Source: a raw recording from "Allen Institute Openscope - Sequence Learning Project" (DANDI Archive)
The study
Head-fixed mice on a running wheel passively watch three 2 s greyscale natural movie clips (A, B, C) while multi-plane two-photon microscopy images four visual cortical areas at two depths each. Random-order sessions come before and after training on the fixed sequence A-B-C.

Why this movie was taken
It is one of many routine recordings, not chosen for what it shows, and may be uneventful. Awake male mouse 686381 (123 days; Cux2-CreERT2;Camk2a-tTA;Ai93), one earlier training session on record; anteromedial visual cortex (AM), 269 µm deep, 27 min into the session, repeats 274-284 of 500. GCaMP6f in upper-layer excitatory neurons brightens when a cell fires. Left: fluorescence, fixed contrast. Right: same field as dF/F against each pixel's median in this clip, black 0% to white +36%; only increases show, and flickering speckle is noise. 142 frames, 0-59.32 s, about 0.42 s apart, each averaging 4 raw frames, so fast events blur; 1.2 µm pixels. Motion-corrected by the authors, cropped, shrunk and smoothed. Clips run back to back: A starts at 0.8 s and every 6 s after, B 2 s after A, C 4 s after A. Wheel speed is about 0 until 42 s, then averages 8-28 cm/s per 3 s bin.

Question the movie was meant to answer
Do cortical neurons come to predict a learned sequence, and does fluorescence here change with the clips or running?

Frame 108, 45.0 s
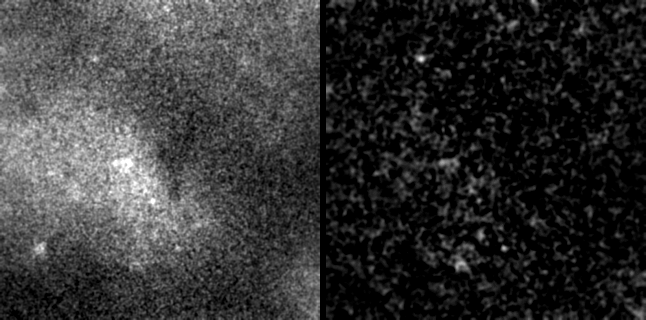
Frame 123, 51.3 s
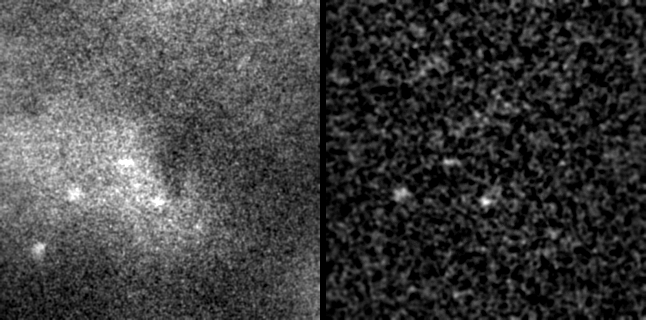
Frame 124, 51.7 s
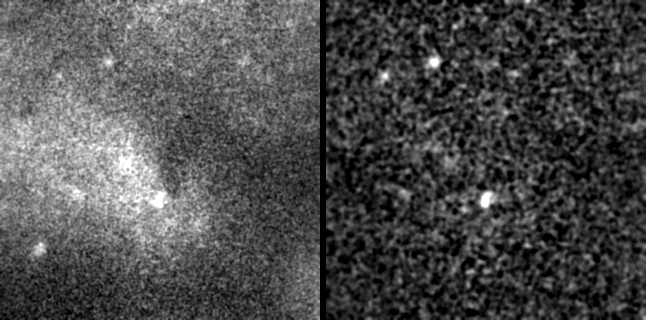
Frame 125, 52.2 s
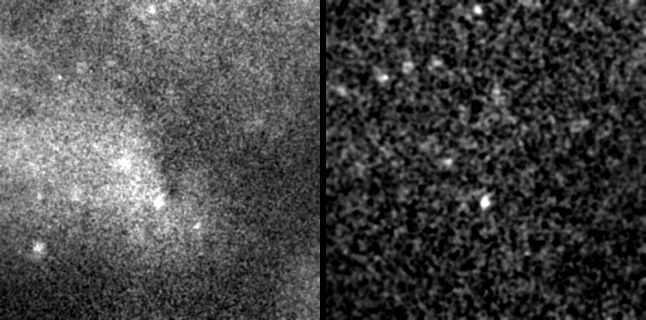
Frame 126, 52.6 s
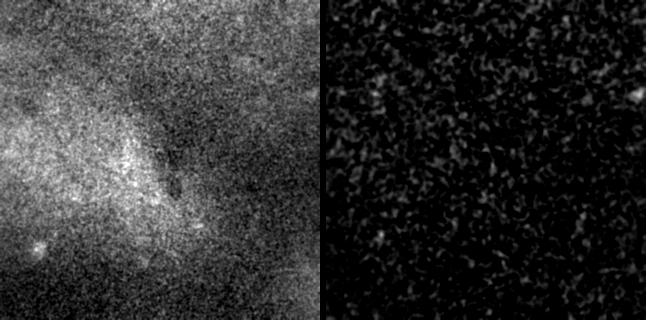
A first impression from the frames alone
The same small set of neurons fires in clip A in near-fixed order, but only once running has begun. Seen: these cells brighten at 43.8-44.2, 49.6-50.5 and 54.7-56.4 s. The left-border soma and a right-border cell come about 0.7-1.0 s into A, and the left-glow neuron peaks about 1.2-1.6 s into A. The positions repeat between 43.8, 50.5 and 55.5 s. The notes record this in 3 of 3 running As and in 0 of 7 still As. Known: running makes AM responses more reliable even though average activity can fall. Inference: this looks closer to a switch from absent to reliable than to a modest gain change, and the order resembles successive scenes of A being encoded by different cells. Arousal or elapsed time could replace running as the cause, and the cells were picked after seeing the data.

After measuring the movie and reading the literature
Three brain cells answer one clip only while running
In a higher visual area of one mouse, three neurons showed no detectable response to a film clip in seven showings while the mouse stood still. They fired at fixed moments of it in all three showings while it ran, and two of the three clearly did so again in the one running showing of a recording from four days earlier.

Some tests the causal claim needs could not be run: pupil and eye position, all 500 As, and a z-stack are not available, and only two running bouts were seen. What follows is about three cells in one plane of one mouse.

The first reader saw a small set of AM neurons firing in clip A once the mouse ran. Three of its four cells hold up. The left-border, inner right and left-glow cells are at noise level in 7 of 7 still As (z at most 2.7) and respond in 3 of 3 running As (z 4.4 to 13.5, dF/F 0.13-0.32). The first two rise together 0.4-0.8 s into A; left-glow peaks one or two samples later. The outer right cell fails, once starting before the clip. Of 22 sites active in running, 19 are not A-locked in all three As, so this is not a general awakening of the field. A measure that picks no cells still finds repetition at 6 s in running A, not in still A.

The strongest support is the same field four days earlier in random clip order. With places carried over by image registration, left-glow and inner right respond in the one fast-running A, in the same order, and in 0 of 10 others; left-border gives only a sub-threshold rise. No random triple of 20,000 scores as high. Together, two cells are 4 of 4 against 0 of 17, the third 3 of 4 against 0 of 17.

Could the data handling produce it? Averaging four frames blurs timing to 0.42 s, so finer order cannot be read, and it cannot create clip locking. The excerpt has 11 of 500 repeats and a single change from rest to running, so time and state are confounded within it. Each plane is a single optical section. A static spot dims 10-15% early in running, but texture and displacement in event frames match other running and resting frames in both movies.

Running, arousal and eye position remain unseparated. Nor is 'absent' shown: the still response is about 2% of the running one, with upper limits of 5-17%, and weak spiking can escape this indicator. Neighbours answer clip C at rest, so the plane is not off. Other animals differ: a modest gain in LM, none in PM.

Nearest in print, PMC8967903 shows that running raises single-neuron reliability in visual areas including AM, with gratings; stable per-cell running modulation is known in V1, and state-dependent movie responses across areas. What is left is a small, clear case with cells recognised across days: a new case of a known kind.

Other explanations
1. Eye or pupil change with running places the clip on the receptive fields (about 15% as main cause; overlaps with gating). Untested.

2. Elapsed time or slow arousal, not running itself (about 10%). For: one transition in this clip; cell (40,193) rises before 42 s. Against: a second running bout on another day. General arousal is not separated.

3. Focus or motion artefact (about 4%). For: the static spot dims about 10-15% at 43-48 s, and block correlation to a still reference falls from about 0.91 to 0.88. Against: single-frame texture correlation outside active cells is 0.683 in event frames, 0.677 in other running frames, 0.685 at rest; displacement 0.29, 0.29, 0.26 px; same picture in rec_16015032 (0.713, 0.704, 0.711); resting contrast of the cells unchanged, though with few frames.

4. Learned A-B-C prediction (<5%). Against: fires in a random-order block. Not excluded, as C preceded that A, as in training.

5. Running-onset signal (<3%). Against: 6 s period in sustained running and absence in B and C (0 of 3 and 0 of 2 for each of the three cells).

6. Selection or noise (<2%). Against: checks.

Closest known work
Nearest: PMC8967903 (Christensen & Pillow 2022; opened). Same: Allen GCaMP6f data with AM; single-neuron reliability rises with running although average AM activity tends to fall. Differs: reliability from drifting gratings, averaged. Left as new: named cells in AM with clip-locked timing, undetected at rest, seen again on another day.

PMC9481246 (opened). Same: similarity of natural-movie responses between repeats depends on running and pupil across visual areas. Differs: population measure, electrodes, no cross-day cells.

PMC5289925 (opened). Same: a V1 cell's degree of running modulation is stable over 14 days. Differs: V1, size-tuning stimuli.

PMC8397750 (opened). Same: V1 movie responses are time-fixed episodes with variable gain. Differs: gain varies over weeks; link to running said to be unclear.

PMC12796763 (opened): running enhances visual-speed encoding in medial higher areas; moving dots, electrodes.

PMC5030095 (opened): running effects on V1 cells depend on context.

Only passages, not whole papers, were read.

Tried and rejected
- Whole-field brightening: follows the clip cycle at rest and in running, nearly additive, probably screen light; removed.
- Right pair as a unit: outer cell inconsistent.
- 'Running makes everything repeat': of 22 running-active sites only 3 are A-locked in 3/3 and none is B-locked in 3/3; PM mouse shows no gain.
- Slow walking as enough: no response in rec_16015032 As in bins <=4 cm/s.
- A finer sequence of scenes: only two steps are resolved.
- Focus or motion at event frames: not different from other frames.

